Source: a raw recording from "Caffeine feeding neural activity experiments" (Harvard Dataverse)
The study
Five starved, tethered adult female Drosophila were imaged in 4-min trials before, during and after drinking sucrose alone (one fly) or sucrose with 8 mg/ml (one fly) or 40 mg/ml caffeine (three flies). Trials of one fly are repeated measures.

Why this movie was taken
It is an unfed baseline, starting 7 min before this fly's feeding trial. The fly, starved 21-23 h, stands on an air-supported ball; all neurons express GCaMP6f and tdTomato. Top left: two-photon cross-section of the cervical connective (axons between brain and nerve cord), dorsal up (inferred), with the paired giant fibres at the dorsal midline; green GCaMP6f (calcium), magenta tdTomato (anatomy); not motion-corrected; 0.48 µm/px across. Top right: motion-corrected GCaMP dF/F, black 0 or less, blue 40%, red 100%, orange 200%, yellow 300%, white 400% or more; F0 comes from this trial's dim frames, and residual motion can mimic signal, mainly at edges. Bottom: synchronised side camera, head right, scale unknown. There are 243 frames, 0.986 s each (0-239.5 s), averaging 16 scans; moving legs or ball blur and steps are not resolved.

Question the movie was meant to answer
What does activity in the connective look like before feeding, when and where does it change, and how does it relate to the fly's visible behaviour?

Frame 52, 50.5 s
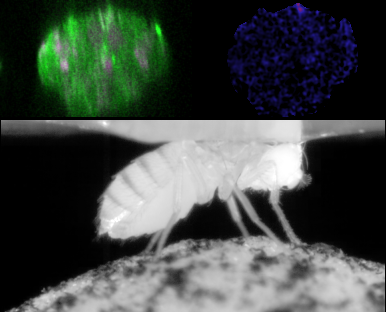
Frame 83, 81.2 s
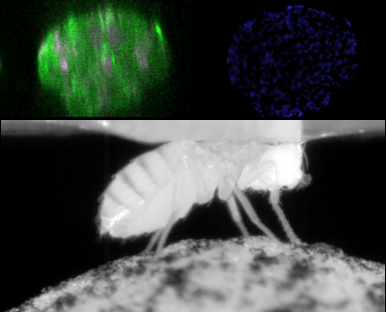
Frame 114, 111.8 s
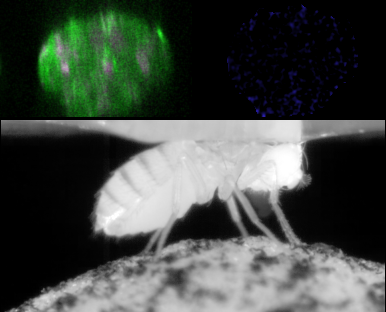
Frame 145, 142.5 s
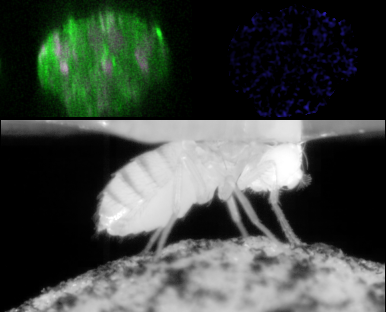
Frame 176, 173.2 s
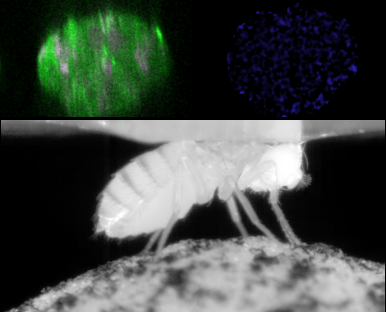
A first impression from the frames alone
One dorsal-midline axon group fires isolated 1-2 s calcium transients during standing, at the site of the largest stepping-related peak. Seen: the same one-sided site brightens at 33.6, 40.6, 49.5, 136.6, 144.5, 204.9 and 231.6 s with no visible movement of legs, ball or proboscis. It also gave the strongest signal of the trial (about 300% dF/F) when stepping resumed at 16.8 s. The notes report GCaMP6f rising with tdTomato almost unchanged for the early events and at 136.6 and 144.5 s, so these are mostly calcium. Inference: the axons may carry motor readiness or unexecuted walking drive, an alerting or sensory input, or drive to parts the camera misses (far-side legs, neck, antennae, halteres). Because the site lies at the very dorsal edge, a neighbouring peripheral nerve or the giant fibre itself is also possible.

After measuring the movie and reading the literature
Dorsal neck axons flash while fly stands still
In one recording of a standing fly, two spots on the upper edge of its neck nerve flashed with calcium at seven clear moments when the side camera saw no triggering movement, yet each time the nerve itself shifted very slightly, hinting at a hidden body movement; a second fly did not show that shift.

After about 20 s of walking this unfed fly mostly stood, sometimes extending its proboscis. In standing, one spot on the dorsal rim of its neck connective brightened at 7 of the 7 times the first reader listed, 10 to 19 noise units above baseline, plus four weaker times. In the uncorrected image GCaMP rose 21-70% while tdTomato stayed within 7%; the tissue shift present would have dimmed the spot by 2-4%. These are calcium signals. Binning of 16 scans limits what can be said about their duration, but did not create them.

The description needs three changes. It is not a single site: a left dorsolateral spot co-fires in 5 of 7 events, and no other rim location does so in even 3. The giant fibres are not involved: their presumed profiles stay flat, about 11 um below the active spot. And the 300% stepping peak, at the same site, is partly motion, because tdTomato also jumped by 27% in that frame.

Does the spot fire without movement? No camera region shows excess motion, though the same measures detect stepping and proboscis extension. But the connective itself moved: at 7 of 7 large events, and 3 of 3 small ones outside proboscis extension, tdTomato in a window far from the active spots sat slightly more ventral (about 0.13 px; p at most 0.0006 against four two-sided baselines). Proboscis extension moves it the same way by 2-3 px. I infer that these bursts accompany a small hidden act, more likely than unexecuted walking drive, at about 50%.

Evidence against this must be weighed. The test was devised after seeing the data. Most ventral shifts above 0.1 px (19 of 28) have no burst, and measured only against later frames the effect is weak (p 0.064). A small event at proboscis-extension onset shifts the other way. Above all, a second fly with 8 comparable dorsal-rim flashes in standing shifts ventrally in only 3 of 8. The displacement link therefore stands for one trial of one fly. Cause, direction of signalling and cell identity are untested.

Repetition of the flashes is 1 of 5 movies, at other positions. The same fly 13 min earlier shows none, though its site was almost silent even in stepping. Three movies have too little standing.

The source paper, in the passages read, averages the connective and does not describe these events. The nearest work opened reports walking-related descending axons across the dorsal connective and a few rest-encoding ones near the giant fibres. This is a real, modest new case of a known kind.

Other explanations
1. Central activity with no movement (motor readiness, unexecuted walking drive, alerting): about 22%. For: 0 of 8 camera regions show excess motion energy at lag 0 (p 0.09-0.85; 7 regions re-tested, p 0.29-0.94); same site is active in stepping; no consistent displacement in the second fly. Against: 7 of 7 displacement in this trial.
2. Sensory or other input unrelated to an act (airflow, odour, vibration): about 17%. A vibration or puff could move the nerve and excite axons together; not testable. Published odour-encoding DNs lie dorsally beside the giant fibres (PMC9605690).
3. Peripheral nerve or motor axon at the dorsal edge rather than a connective tract: about 8%. M sits in a bump at the extreme rim; not resolvable.
4. Giant fibre itself: under 2%; flat in all events.
5. Motion, focus or display artefact for the standing events: under 2%; tdTomato flat, and the observed ventral shift predicts 2-4% dimming, not 21-70% brightening. For the stepping peak, partial contamination is likely.
6. Proboscis movement seen by the camera: under 3% as general cause. A pixel-wise search gave one weak hit near the proboscis (family-wise p=0.04), probably driven by event 235 with the proboscis already partly out; region test p=0.29.

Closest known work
NEAREST: PMC9605690 (Aymanns et al. 2022; opened, passages read). Same coronal connective imaging, DN-only. Walking DNs spread through the dorsal connective; a very small fraction encode rest, some medially close to the giant fibres, proposed to suppress behaviour or hold tone; some dorsal DNs beside the giant fibres encode odour. Left as new: isolated 1-2-bin co-firing of two dorsal-rim spots within one standing bout, and its coincidence with a sub-pixel displacement of the connective (one trial).
PMC10076225 (Chen et al. 2023; opened, passages): ascending axons encode rest, walking, puffs, proboscis extension; cell-type based, no such events in the passages read.
PMC6197219 (Chen et al. 2018; opened, passages): MAN and MDN transients in the connective, left-right r 0.93-0.96; here the mirror midline spot is silent.
PMC9411199 (source; opened, passages): as above.
PMC4393157 (abstract only): descending dopaminergic activity rises with a subset of leg movements.

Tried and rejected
Artefact tests for standing events: raw two-colour check, mirror and edge controls, simulated shifts. Averaging and display: 16-scan binning and smoothing can shorten, blend or merge bursts and set the 1-2 s duration, but cannot create a local GCaMP rise with flat tdTomato; the events also appear in the raw panel, so dF/F registration did not create them. Giant-fibre origin rejected. Camera-visible trigger not found; the same measures detect stepping and proboscis extension. Displacement re-run with seven baselines, circular shifts and leave-one-out: holds in this trial. Re-run in low-caffeine fly 1: fails. First cross-movie scan had an ROI offset bug, redone. Searches for standing transients or hidden-movement precedents gave only the related work cited.

